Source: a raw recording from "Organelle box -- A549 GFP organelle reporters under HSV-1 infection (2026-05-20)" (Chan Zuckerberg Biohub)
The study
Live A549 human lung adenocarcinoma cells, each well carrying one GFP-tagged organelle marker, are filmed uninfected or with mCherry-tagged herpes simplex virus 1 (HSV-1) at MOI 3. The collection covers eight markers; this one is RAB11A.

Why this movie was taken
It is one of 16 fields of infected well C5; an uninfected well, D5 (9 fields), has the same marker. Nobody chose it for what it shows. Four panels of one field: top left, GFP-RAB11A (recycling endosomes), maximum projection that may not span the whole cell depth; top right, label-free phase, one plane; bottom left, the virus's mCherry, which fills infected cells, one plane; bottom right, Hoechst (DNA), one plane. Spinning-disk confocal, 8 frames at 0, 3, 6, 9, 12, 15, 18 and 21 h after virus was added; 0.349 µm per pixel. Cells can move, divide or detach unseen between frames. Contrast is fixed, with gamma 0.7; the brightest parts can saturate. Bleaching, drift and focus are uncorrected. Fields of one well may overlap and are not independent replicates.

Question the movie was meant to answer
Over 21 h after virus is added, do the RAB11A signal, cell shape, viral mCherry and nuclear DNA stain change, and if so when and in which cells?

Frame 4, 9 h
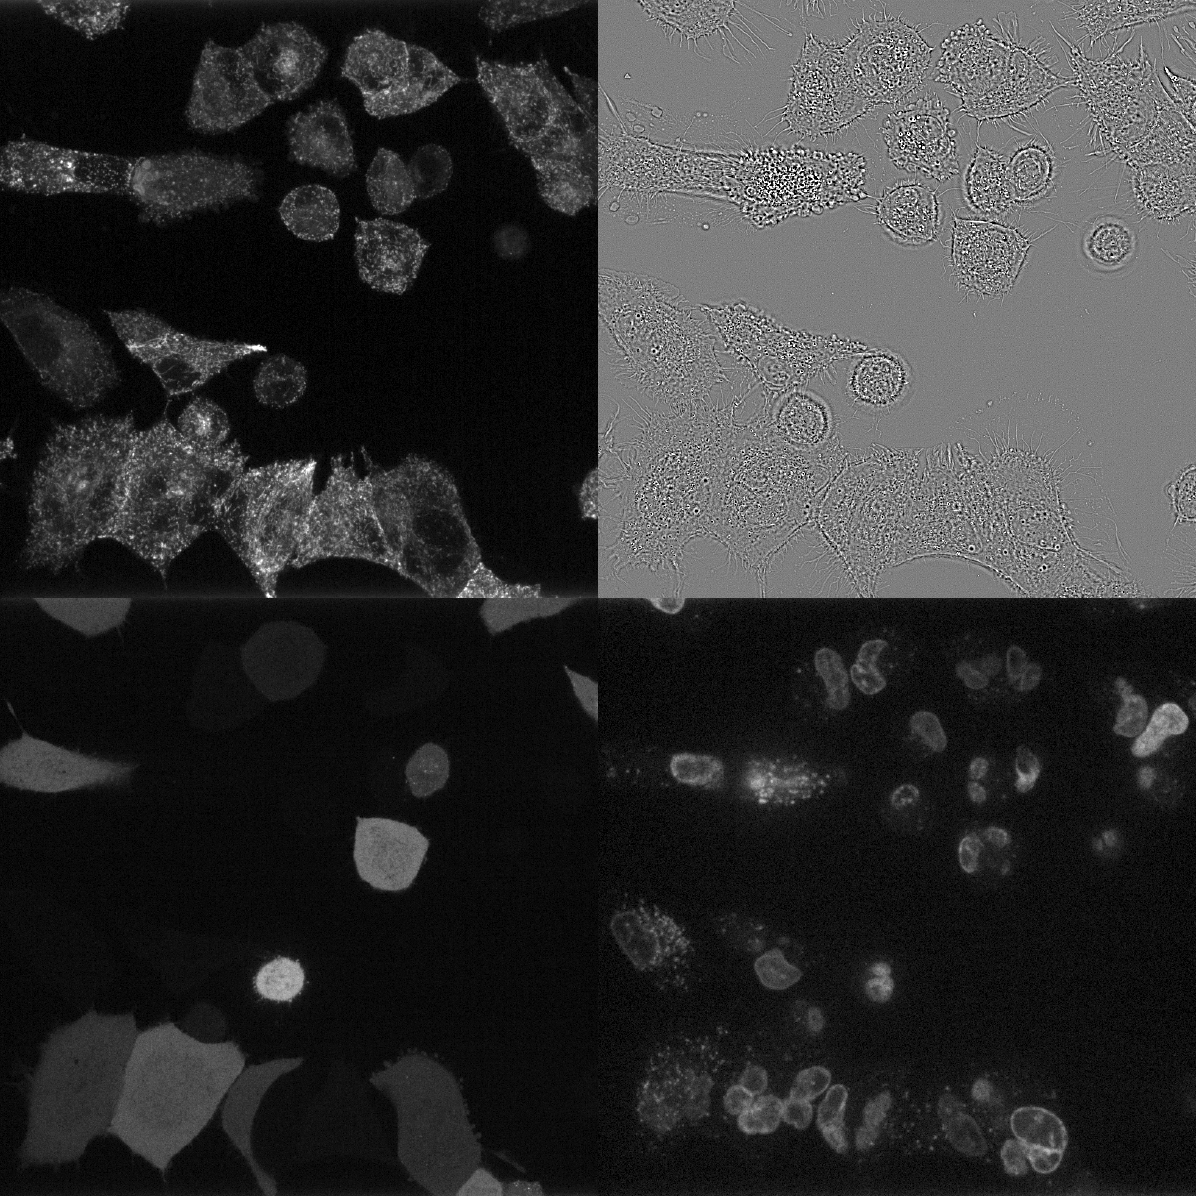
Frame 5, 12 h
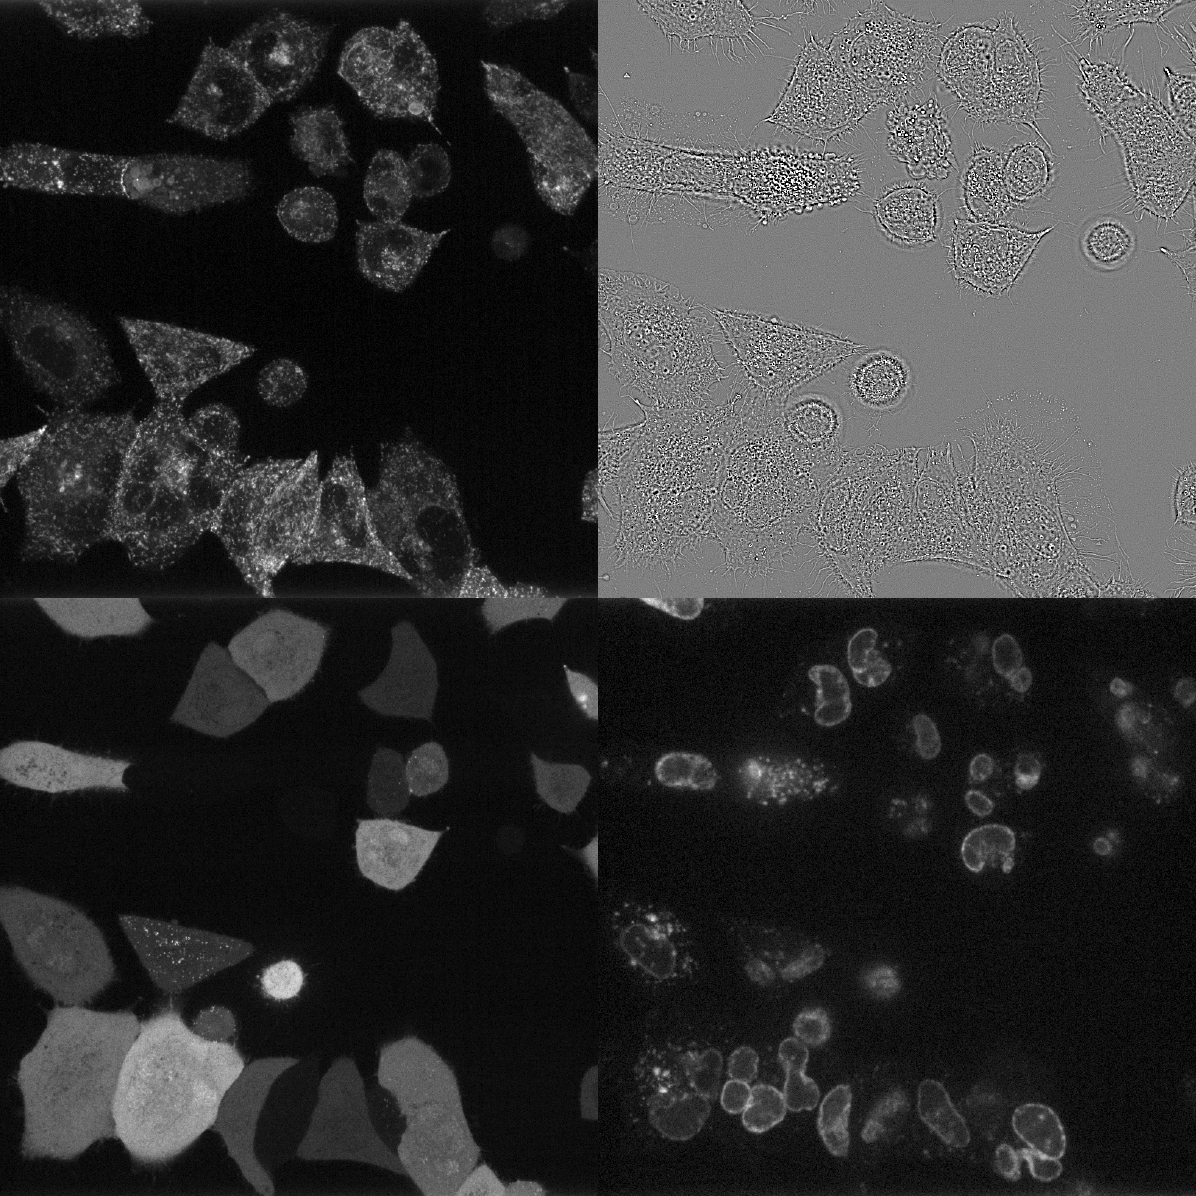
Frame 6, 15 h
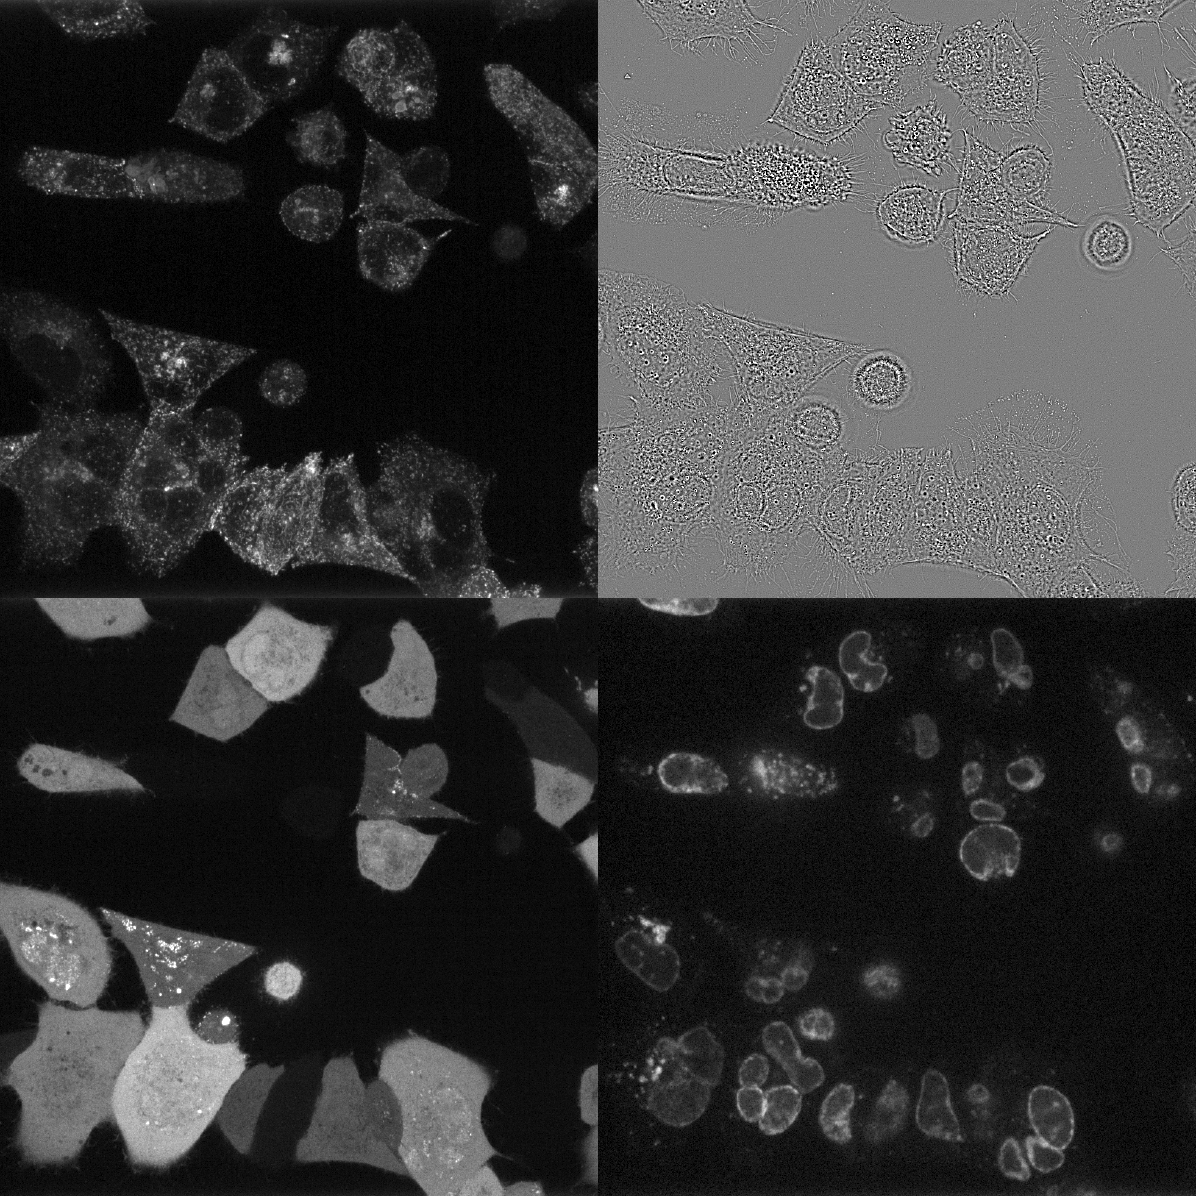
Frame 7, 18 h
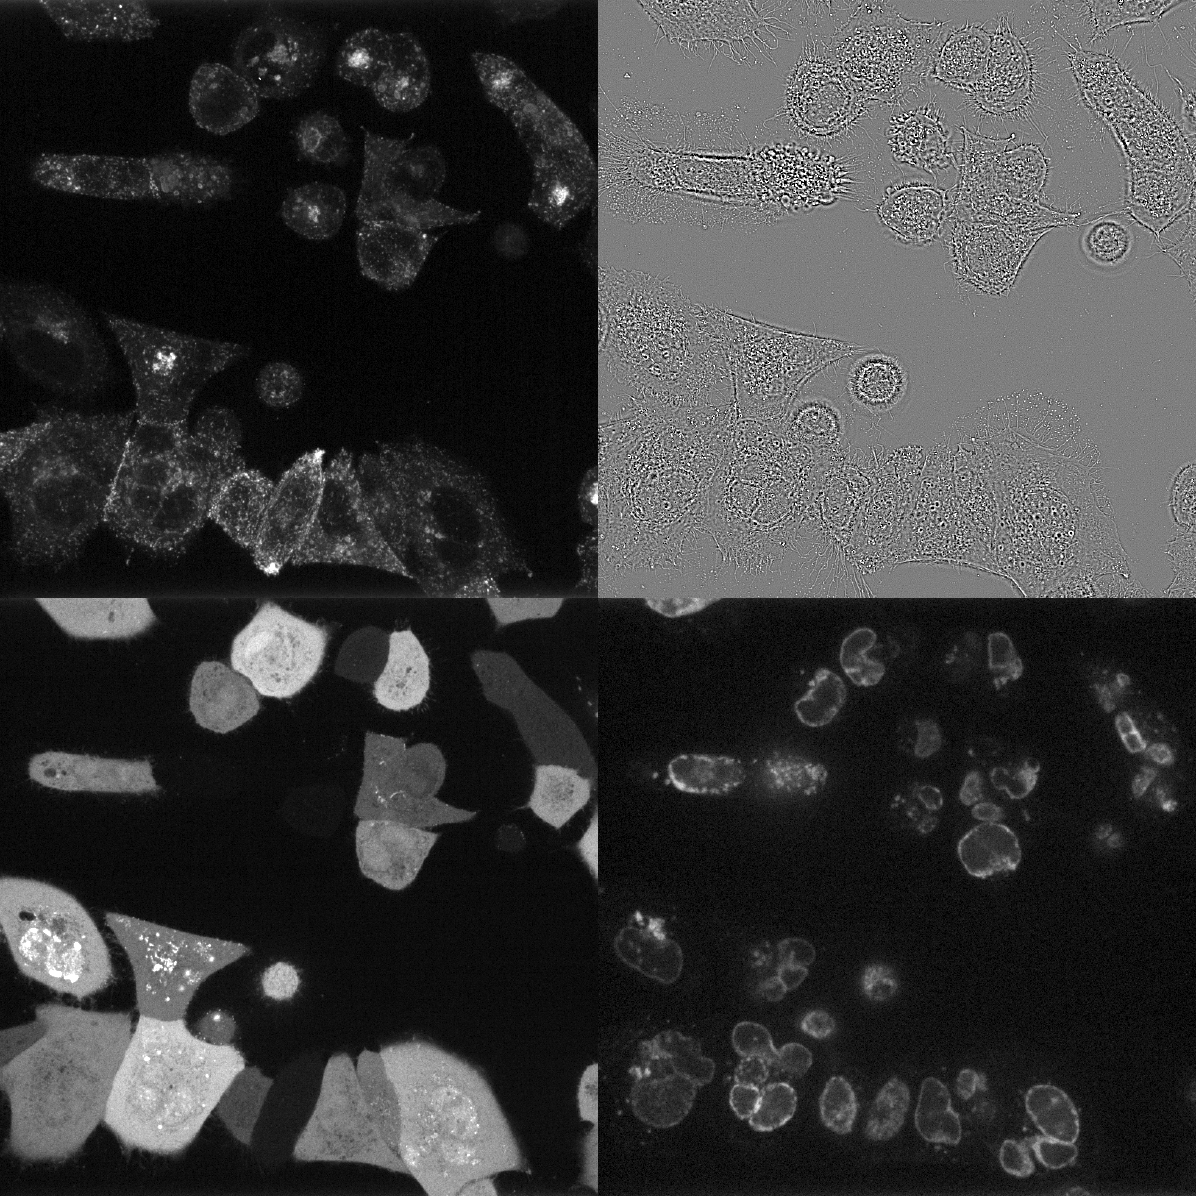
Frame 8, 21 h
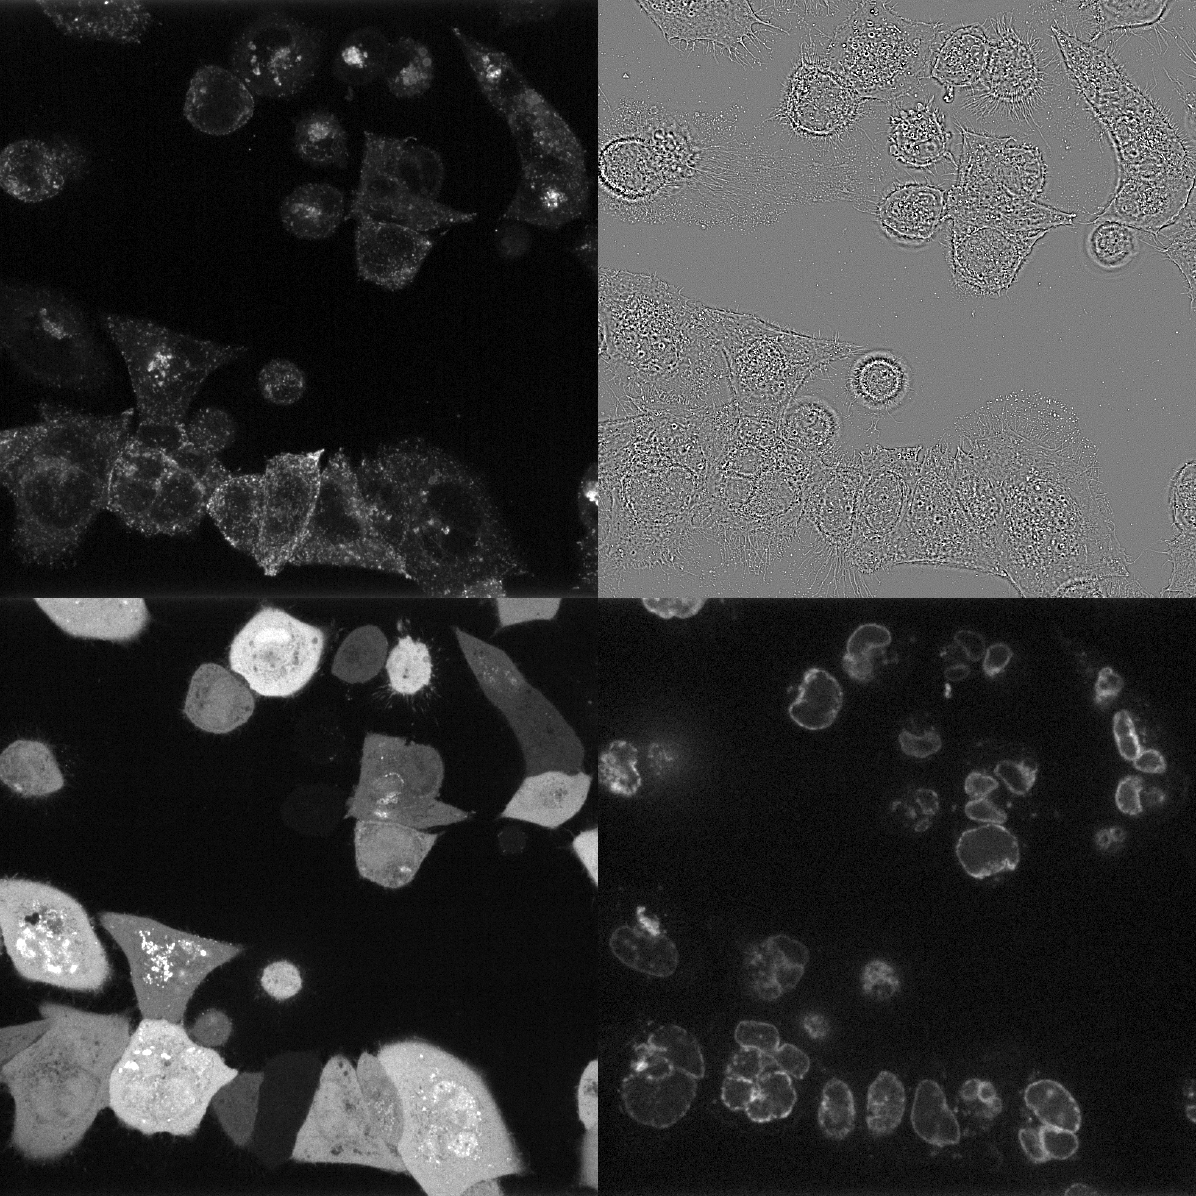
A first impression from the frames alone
Coarse mCherry bodies lie mostly within the nuclear outline in some cells and in the cytoplasm in others. Seen: from 15 h the broad cell builds large mCherry bodies mostly inside its Hoechst rim, and the rightmost cell does so by 18 h. The triangular cell holds its bodies through the cytoplasm over the same hours. Inference: these may be different stages of viral assembly, different blocks (nuclear egress against cytoplasmic envelopment), or two kinds of body, with lysosomal mCherry in the cytoplasm. The background does not say which viral protein, if any, carries the mCherry, and one plane cannot exclude bodies pressed against the nucleus.

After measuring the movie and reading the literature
Red herpes-virus clumps: nuclear, cytoplasmic, often both
In herpes-infected cells the red viral label forms bright clumps that lie mostly inside the nucleus of a few cells but in both nucleus and cytoplasm of most clump-bearing cells, a picture that resembles published viruses with a fluorescent capsid protein, although this virus's label is not identified.

What cannot be tested comes first. The archive does not say what the mCherry is attached to, and there is no capsid, lysosome or lamin label. Where the bodies lie can be measured; what they are cannot.

Seen. HSV-1 builds capsids in the nucleus and completes virions in the cytoplasm, so a virion label could gather in either. The broad left cell is the clear nuclear case: from 15 h grain and lumps fill its Hoechst outline, with 78, 89 and 88% of body area inside a nucleus occupying about 29% of the cell. At 15 h its very brightest lumps are less nuclear (44%). The rightmost cell is nuclear too (64-89%), but its bodies are small grains. The triangular cell is cytoplasmic only at 15 h (8% nuclear); by 18-21 h about 30% is nuclear, just its share of area. The contrast is therefore one of degree.

Among 17 body-bearing cells counted by eye at 18 h in four infected fields, 5 are mostly nuclear, 10 have both kinds, 2 are unclear and none is clearly cytoplasm-only. Bodies recur in all three extra fields, but mostly-nuclear cells in only one of them. All are one well. Early frames and the one uninfected field have no bodies.

Inferred. The best guess, at about one half, is a label on a virion component such as VP26. Nagel 2012 (PMC3432071), the nearest paper opened, shows grainy nuclei, nuclear aggregates growing with time, and cytoplasmic dots. Against it, most bright cells stay diffuse and the diffuse signal fills nucleus and cytoplasm almost equally, as free mCherry would. Lysosomal mCherry could supply the cytoplasmic bodies: their overlap with Hoechst-positive spots was slightly raised in two cells but not significant. Blocked egress or envelopment cannot be judged.

The broad and triangular cells switch on between the same frames, so stage alone fits poorly. But sampling is every 3 h, and at 12 h the triangle's puncta overlie blurred nuclei as well, so no order of appearance is claimed.

Could the data handling make this? mCherry and Hoechst are single planes, not projections, so a maximum projection did not stack bodies onto nuclei. One plane can still misplace bodies where nuclei are out of focus, as in the triangle. Gamma was undone before measuring, but saturation merges lumps and inflates sizes at 18-21 h. Neither explains the rim-bounded bodies of the broad cell.

What is left as new is a description in live A549 cells: a known kind of picture, and a warning that this mCherry is not only a cell fill.

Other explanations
1. Two kinds of body, cytoplasmic ones lysosomal or autophagic mCherry: about 0.2. For: mCherry can be released and persist in lysosomes (established knowledge; abstract); in triangle and right cell the cytoplasmic bodies lie on Hoechst-brighter spots slightly more than shifts (43 v 34; p 0.07-0.25 in five of six cell-times, 0.65 in the other). Against: none is significant, and the oval shows none (p 0.49-0.57). Low power; not excluded.
2. Stage difference alone: about 0.15. Oval and triangle switch on in the same interval yet differ at 15 h, which argues against it. But 3 h sampling is coarse, and at 12 h the triangle's puncta lie over nuclei as well as cytoplasm, with blurred Hoechst, so 'cytoplasm first' is not established.
3. Blocks at egress or envelopment: untestable here.
4. Single-plane geometry: about 0.05 for the oval, whose bodies follow the rim; a real possibility for the triangle at 12-15 h (nuclei partly out of plane), and for rounded cells.
5. Uptake from neighbours: disfavoured by one cell only; a near-dark cell between bright ones has 0 bodies at 15, 18 and 21 h.
6. Noise or bleed-through: excluded by early and uninfected frames.

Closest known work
PMC3432071 (opened), nearest: fluorescent-VP26 HSV-1 gives single nuclear capsids, 'grainy' nuclei, nuclear aggregates increasing with time, and cytoplasmic dots; more aggregates, poorer egress; depends on tag and cell type. Differs: Vero, HeLa, RPE, neurons; mainly fixed; tag known.
PMC12716837 (opened): eYFP-VP26 in U2OS, nuclear versus cytoplasmic capsid area per cell, nuclear assemblons, juxtanuclear clusters. Differs: cryo-fixed at 16 h.
PMC7948757 (opened): cytoplasmic capsids rise late, strong stage variation between cells at MOI 3. Differs: HFF, known tags.
PMC3931630 (not opened, abstract): mCherry cleavage in lysosomes.
Left as new: only a description in live A549 cells with an unidentified mCherry.

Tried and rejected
Automatic nuclear outlines merged Hoechst debris, so hand outlines were used. In other fields the automatic share was below or near the nuclear area share for most cells (e.g. C5_6 B 0.23-0.34 v 0.30-0.36; C5_3 C 0.11-0.38 v 0.30-0.37): no nuclear preference there, though edge pixels contaminate these. C5_8 E falls from 0.78 to 0.17-0.24 at 12 to 18-21 h as the cell brightens and edges dominate; unusable as a time course. RAB11A overlap by shifts: oval p 0.32-0.69, triangle 0.07-0.20, right 0.02-0.07, uncorrected. The dark-cell window of a check was contaminated and redone. A check returned nothing. My first draft said the triangle was 'cytoplasmic first'; a check does not support that firmly and it is withdrawn.

